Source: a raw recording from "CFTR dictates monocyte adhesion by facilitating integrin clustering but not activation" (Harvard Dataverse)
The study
The authors ask how the chloride channel CFTR, mutated in cystic fibrosis, affects monocyte adhesion through integrins. Flow-chamber recordings were made on three days, with or without the chemokine CCL2 and with 0, 10 or 50 µM CFTR inhibitor.

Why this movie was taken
It is one of many fields from the adhesion assay, recorded on 2022-09-14, with CCL2 and 50 µM inhibitor (compound and treatment timing not recorded). The paper describes a chamber coated with P-selectin and ICAM-1. The monocytes' source is not recorded for this assay. The single greyscale panel is transmitted light with DIC-like relief; nothing is labelled, so integrins cannot be seen. Dark bands at top and bottom appear to be the channel walls. Flow runs right to left (inferred); shear stress and time since perfusion began are unknown. No addition during the movie is recorded. There are 30 raw frames, 0.1 s apart (inferred), from 0 to 2.9 s; 512 x 512 px, about 0.97 µm per pixel (inferred). Contrast is fixed, without registration or shading correction. 'Adherence' names the assay, not each cell's behaviour. Cell density differs between fields, and this short clip has no control alongside it.

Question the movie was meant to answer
How do monocytes treated with CFTR inhibitor and CCL2 behave on the coated surface under flow, and which, if any, stay in place or move?

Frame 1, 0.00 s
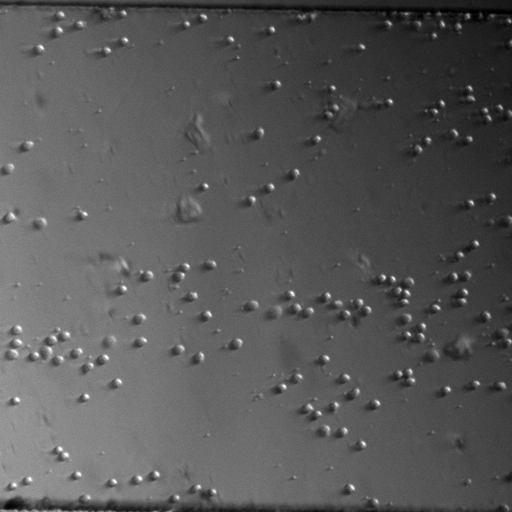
Monocytes lie in a perfused chamber whose floor bears two ligands that normally work in sequence. In flowing blood, P-selectin catches PSGL-1 on the monocyte through fast, short-lived bonds, so the cell tethers and rolls. CCL2, acting through its receptor CCR2, can then switch β2 and α4β1 integrins toward high affinity; of these, the β2 integrins LFA-1 and Mac-1 bind ICAM-1 and can turn rolling into arrest. CFTR exports chloride and bicarbonate. In other work, CFTR-deficient monocytes activate their integrins normally but cluster them poorly, and so adhere less (PMC13685610). Here the cells have had 50 µM inhibitor plus CCL2, so the test is whether they hold against drag, roll, or pass by.

At this moment about 150 cells, roughly 10 µm across, lie between the walls, singly and in loose groups. Most are sharply focused in one plane, so they are probably at or very near the coated floor, while a few blurred, broader ones may sit at another height. Nearly all are round, without obvious spreading, which fits cells that are rolling, newly arrested, or merely settled; a few irregular, low-relief patches 20-40 µm across could be residue or flattened cells. The groups could reflect captured cells helping to recruit others, or simply uneven delivery. Crisp outlines argue against fast free flow, but a single frame cannot separate firmly bound cells from slow rollers; displacement over the coming tenths of a second will.

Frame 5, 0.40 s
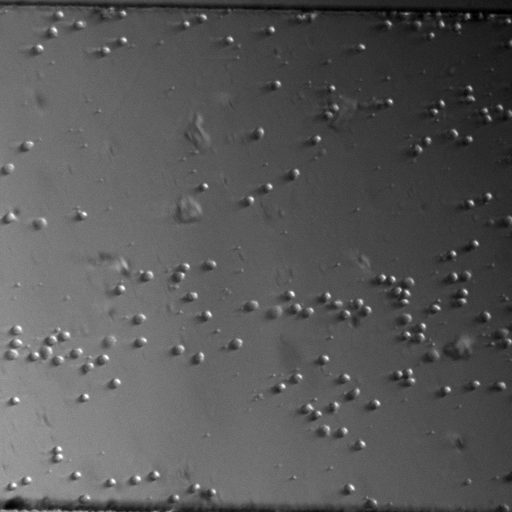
Flow is now sorting the monocytes by how well they hold. Most stay in place over 0.4 s, while a minority creep about 1-2 µm and four travel roughly 4-7 µm, all downstream. Those four average only about 10-17 µm/s, probably far slower than free cells near the floor, so transient bonds are likely braking them.

The motion is stepwise. The farthest mover, a single at the upstream side of mid-channel, slips about 5 µm in the first 0.1 s, a burst near 50 µm/s, and then only creeps. A single near the upper wall advances about 4.5 µm in 0.2 s and then almost stops. Near the lower wall, one cell of a touching pair moves about 1 µm in 0.2 s, then swings roughly 3 µm farther downstream around its slower partner, which itself shifts about 1 µm. Such stop-and-go motion fits tethers breaking and re-forming, probably P-selectin-PSGL-1, though cell contact may also restrain the pair's mover.

The stationary majority may be integrin-arrested on ICAM-1 or pausing between steps; 0.4 s cannot decide. Even the blurred cells stay put, so they too are probably attached.

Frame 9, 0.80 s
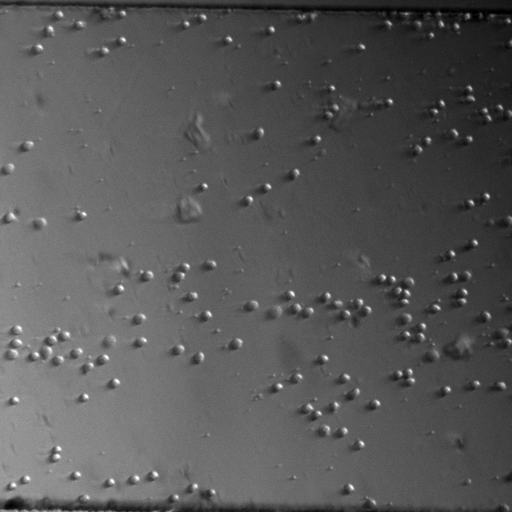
The monocytes now divide more clearly into a firmly held majority and a slowly rolling minority. Most, including the dense central groups, hold position. Perhaps two dozen others creep downstream by about 1-2 µm in 0.4 s, notably singles near both side walls. One near the upper wall and one at the downstream edge of the loose group toward the lower wall advance 3-3.5 µm, or about 8 µm/s. These speeds fit selectin rolling, in which bonds at the cell's rear break as new ones form in front.

The flow they resist shows briefly. A particle about 3 µm wide, too small for a monocyte, leaves the floor at about 0.4 s and is swept downstream at roughly 1 mm/s, visible only as a faint streak. The rollers are about a hundred times slower, so adhesion is braking them strongly. No monocyte is released.

Many creeping cells look small and compact, whereas several of the broader ones stay put. Wider contact might share the load among more bonds, but size or focus could also explain this.

The touching pair stays joined while one cell advances about 2 µm and the other 1 µm. Holding for 0.8 s favours strong attachment, but clustered selectin bonds could also do this. Integrin arrest, and any inhibitor effect, remain unproven.

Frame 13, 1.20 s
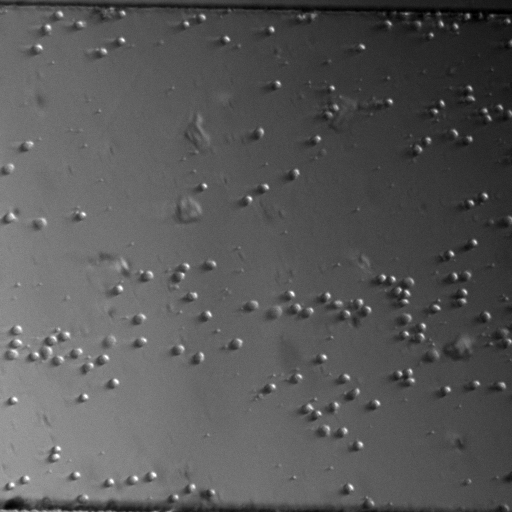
One monocyte now catches, slips and recatches. In the loose group toward the lower wall, a single cell advances only about 1 µm in 0.1 s, jumps about 3 µm downstream within the next 0.1 s, then slows to about 1.5 and then 0.6 µm per 0.1 s, for a total of about 6 µm. The brief burst, at least 30 µm/s, probably marks failure of a load-bearing tether, with new P-selectin-PSGL-1 bonds braking the cell before it is swept away. A close neighbour hardly moves, so under similar local flow the two probably differ in bonding more than in drag.

Elsewhere, rolling continues at the earlier pace: singles near both walls and one in mid-channel advance about 1-2 µm. The dense central groups hold, now through 1.2 s, apart from one cell at a group's downstream edge that creeps about 1 µm. No monocyte clearly arrives from or is lost to the stream, and I see no clear conversion from rolling to lasting arrest. Adhesion is therefore sufficient to retain these cells, but whether integrins carry the load, or the inhibitor alters it, stays open.

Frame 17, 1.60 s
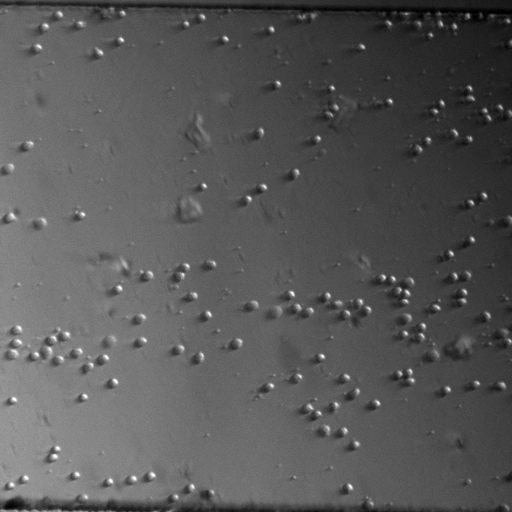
The monocytes keep the same split: most hold, now through 1.6 s, while a minority roll slowly, mostly by about 1-2 µm in this interval. A single near the upper wall goes farthest, about 4 µm. A single at the upstream side of mid-channel goes about 2.5 µm downstream and nearly as far sideways. Straight drag alone would not carry it across the flow, so it is probably pivoting around an off-centre tether as other bonds let go, or following an uneven patch of P-selectin. The lowest cell of the loose group toward the lower wall creeps at about 0.5 µm per 0.1 s, then covers nearly 2 µm of its 3.5 µm in the last 0.1 s, again fitting a tether that yields and is replaced.

In the touching pair near the lower wall, one cell advances almost 2 µm and its partner less than 1 µm, so the two still move unequally while staying together.

I see no clear monocyte release, new capture or rolling-to-arrest change. The holding cells remain round, so firm contact has not led to obvious spreading, and integrin involvement stays untested.

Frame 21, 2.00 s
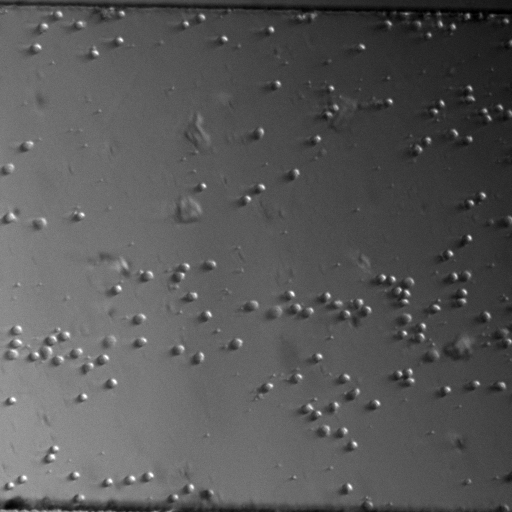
The rolling monocytes keep stepping on separate schedules, as expected if each cell's few load-bearing bonds fail at random. The mid-channel single that veered sideways before advances another 2.5-3 µm and shifts about 1.5 µm sideways, slowing step by step until it is nearly still by 2.0 s. That fits fresh bonds catching it, but the pause is too short to call arrest. The lowest cell of the loose group toward the lower wall, after its slip, advances about 1 µm in 0.1 s and then creeps. A cell beside the lower wall starts abruptly instead, moving about 3 µm, nearly half of it in the first 0.1 s.

A cell near the upper wall progresses about 4 µm at a fairly steady 10 µm/s, which suggests more even bond turnover. The touching pair advances together by about 2 µm, so they are probably rolling as a linked unit.

A faint streak beside the upper wall shows a small particle, not a monocyte, drifting at roughly 0.5 mm/s. The flow there still far outpaces the rollers. The dense groups hold, and I see no clear monocyte detachment or capture. Two seconds of holding strengthens the case for firm adhesion, but without a control it says nothing about CFTR inhibition.

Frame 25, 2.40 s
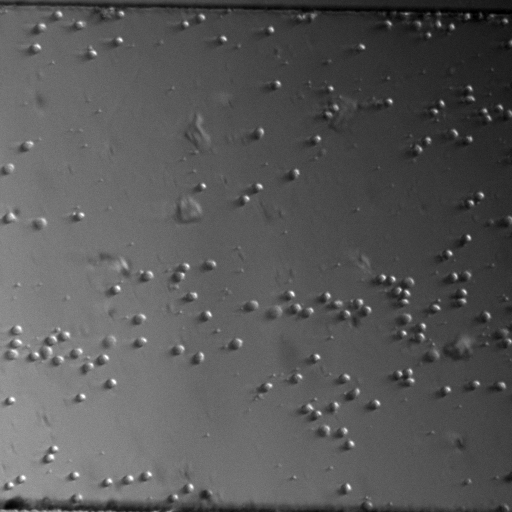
The rolling monocytes keep slipping at about 3-7 µm/s while the firmly held ones stay put, so for now each cell largely keeps its own adhesive state. The lowest cell of the loose group toward the lower wall advances about 3 µm, while its neighbours hold. Near the upper wall two singles move about 2 µm, and several near the lower wall move 1-2 µm. Upstream in mid-channel, one cell moves about 1.5 µm as its close neighbour stays still.

In channels like this, shear is usually lower beside the side walls, and the small particle seen drifting there was slower than the one farther out, so stronger drag probably does not explain the movers there. Fewer or weaker bonds, patchy ligand or more recent arrival could; the dense central groups may also shelter one another.

The touching pair moves about 1 µm together, supporting a linked unit. I see no clear monocyte release, capture or switch to arrest. Holding through 2.4 s fits integrin binding, but neither that nor an inhibitor effect is shown.

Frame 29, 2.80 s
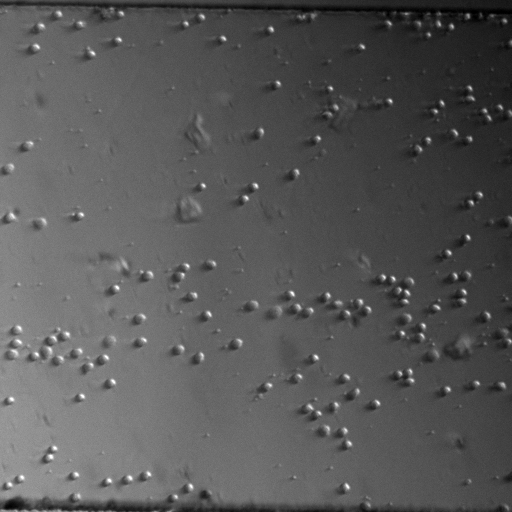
A free cell now shows how strongly the attached monocytes are braked. Between 2.5 and 2.6 s a cell-width streak enters upstream, crosses the field not far from the upper wall and leaves downstream without stopping. It covers more than 270 µm within about 0.1 s, at least 2.7 mm/s, hundreds of times faster than any roller. Its height is unknown, so it may have passed without touching the ligands.

The rollers keep making and breaking tethers while most cells hold, so the two adhesive states persist to 2.8 s. The clearest mover, a single in mid-channel, advances about 4 µm, roughly 10 µm/s, speeding up over several frames with no sudden jump. This fits overlapping selectin bonds that form slightly too slowly to replace those that fail. Its close neighbour shifts by 1 µm at most, so local flow alone is unlikely to explain the difference.

A cell at the downstream edge of a dense central group, which had already crept about 4 µm, slips nearly 2 µm more, so sheltering inside a group is incomplete. Singles near both walls creep 1-2 µm, and the touching pair again moves just under 1 µm.

I see no monocyte released from the floor, new capture or clear spreading. Cells treated with inhibitor and CCL2 can thus hold or roll here, but whether integrins carry the holding cells, and whether CFTR matters, needs integrin blockade and untreated controls.

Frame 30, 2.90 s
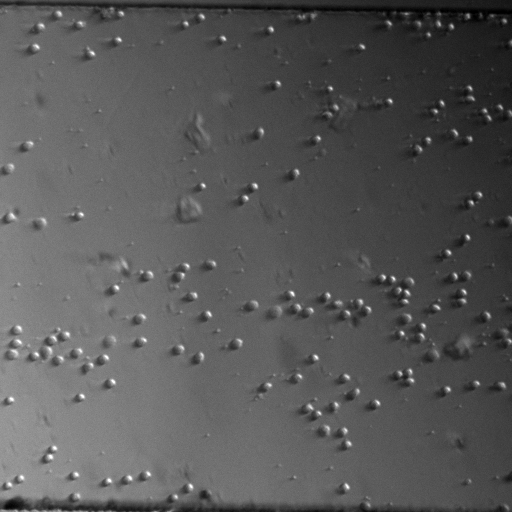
The monocytes are essentially unchanged over this last 0.1 s: the dense central groups hold their arrangement, and the rollers shift by 0.6 µm at most. A cell rolling at 10 µm/s would cover only about 1 µm in this time, so the stillness does not mean the rollers have arrested. It does show that none of the cells I can follow made another multi-micrometre slip, of the kind expected when a load-bearing tether fails.

Across 2.9 s, most cells stay attached, about forty creep or step downstream by more than 2 µm, and none clearly leaves. The one free cell, seen between 2.5 and 2.6 s, crossed at 2.7 mm/s or more, so the rollers are clearly being braked and not simply drifting. That this braking comes from selectin tethers remains an inference, though the likely one, and integrins are plausible for the holding cells. Whether CFTR inhibition changes that balance would need matched controls and longer tracking.

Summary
Monocytes in flow usually tether and roll when PSGL-1 binds P-selectin. CCL2 signalling can then activate integrins, and binding to ICAM-1 turns rolling into arrest. In this field about 150 cells were already attached at 0.00 s; roughly 70% moved less than 1 µm by 2.90 s, staying round without obvious spreading. About forty others moved more than 2 µm downstream, the fastest travelling about 16-18 µm in total, or 5-6 µm/s on average. Their motion mixed steady creep with pauses and jumps, including slips of about 5 µm in the first 0.1 s and 3 µm in 0.1 s before 1.20 s, as expected if a few bonds carry the load and are replaced as they fail.

A free cell crossing at 2.50-2.60 s travelled at least 2.7 mm/s, so rollers are braked several hundredfold. Rollers did not all keep their pace: a few slowed strongly, while another single sped up after barely moving until 0.80 s. Adhesive state therefore shifted within seconds, although I saw no clear monocyte detachment or new capture.

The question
With CCL2 and 50 µM inhibitor, most monocytes stay in place and a minority roll or step slowly downstream; comparing 0.00, 0.80, 1.60, 2.40 and 2.90 s shows this best. The dense central groups keep almost the same arrangement, while singles near both side walls, and some in mid-channel, advance.

Same-day fields put this in context. Without CCL2, about 95% of cells moved more than 1 µm in one vehicle field and 91% in one inhibitor field. With CCL2, 8% moved in one field without inhibitor, against 29% here and 14% and 68% in two other inhibitor fields. Holding therefore goes with CCL2, which favours chemokine-driven arrest, probably through integrins, over passive sticking. An inhibitor effect is possible, since CFTR-deficient monocytes cluster integrins poorly after chemokine (PMC13685610), but fields vary too widely, and there are too few, to show it. Integrin blockade, more fields, known shear and longer recording are needed.

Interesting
1. Some rollers slow sharply. One toward the lower wall covers about 12 µm by 1.60 s, then only about 2 µm; another, upstream in mid-channel, makes about 8 of its 12 µm by 0.80 s. Both slow near small particles on the floor, so surface residue may brake them; integrin engagement or denser ligand could too. The slowing is clear; the cause is uncertain. Longer tracking with β2-blocking antibody on a clean surface would test it.

2. Rolling cells drift sideways in opposing directions. Near the upper wall, one shifts about 4 µm toward the wall and another about 3 µm away, while a mid-channel cell veers about 6 µm, so a shared crossflow is unlikely. The touching pair also turns: its trailing cell moves ahead while staying close. Off-centre tethers or cell-cell bonds seem plausible, with moderate confidence. Labelled P-selectin and PSGL-1 blockade could separate them.

3. Broader cells mostly hold, while movers are mostly compact, though many compact cells also hold. Larger contacts, cell subtype or activation could explain this; confidence is low because the size difference is small among isolated cells and focus affects apparent size. Footprint imaging with CD14/CD16 labelling would help.

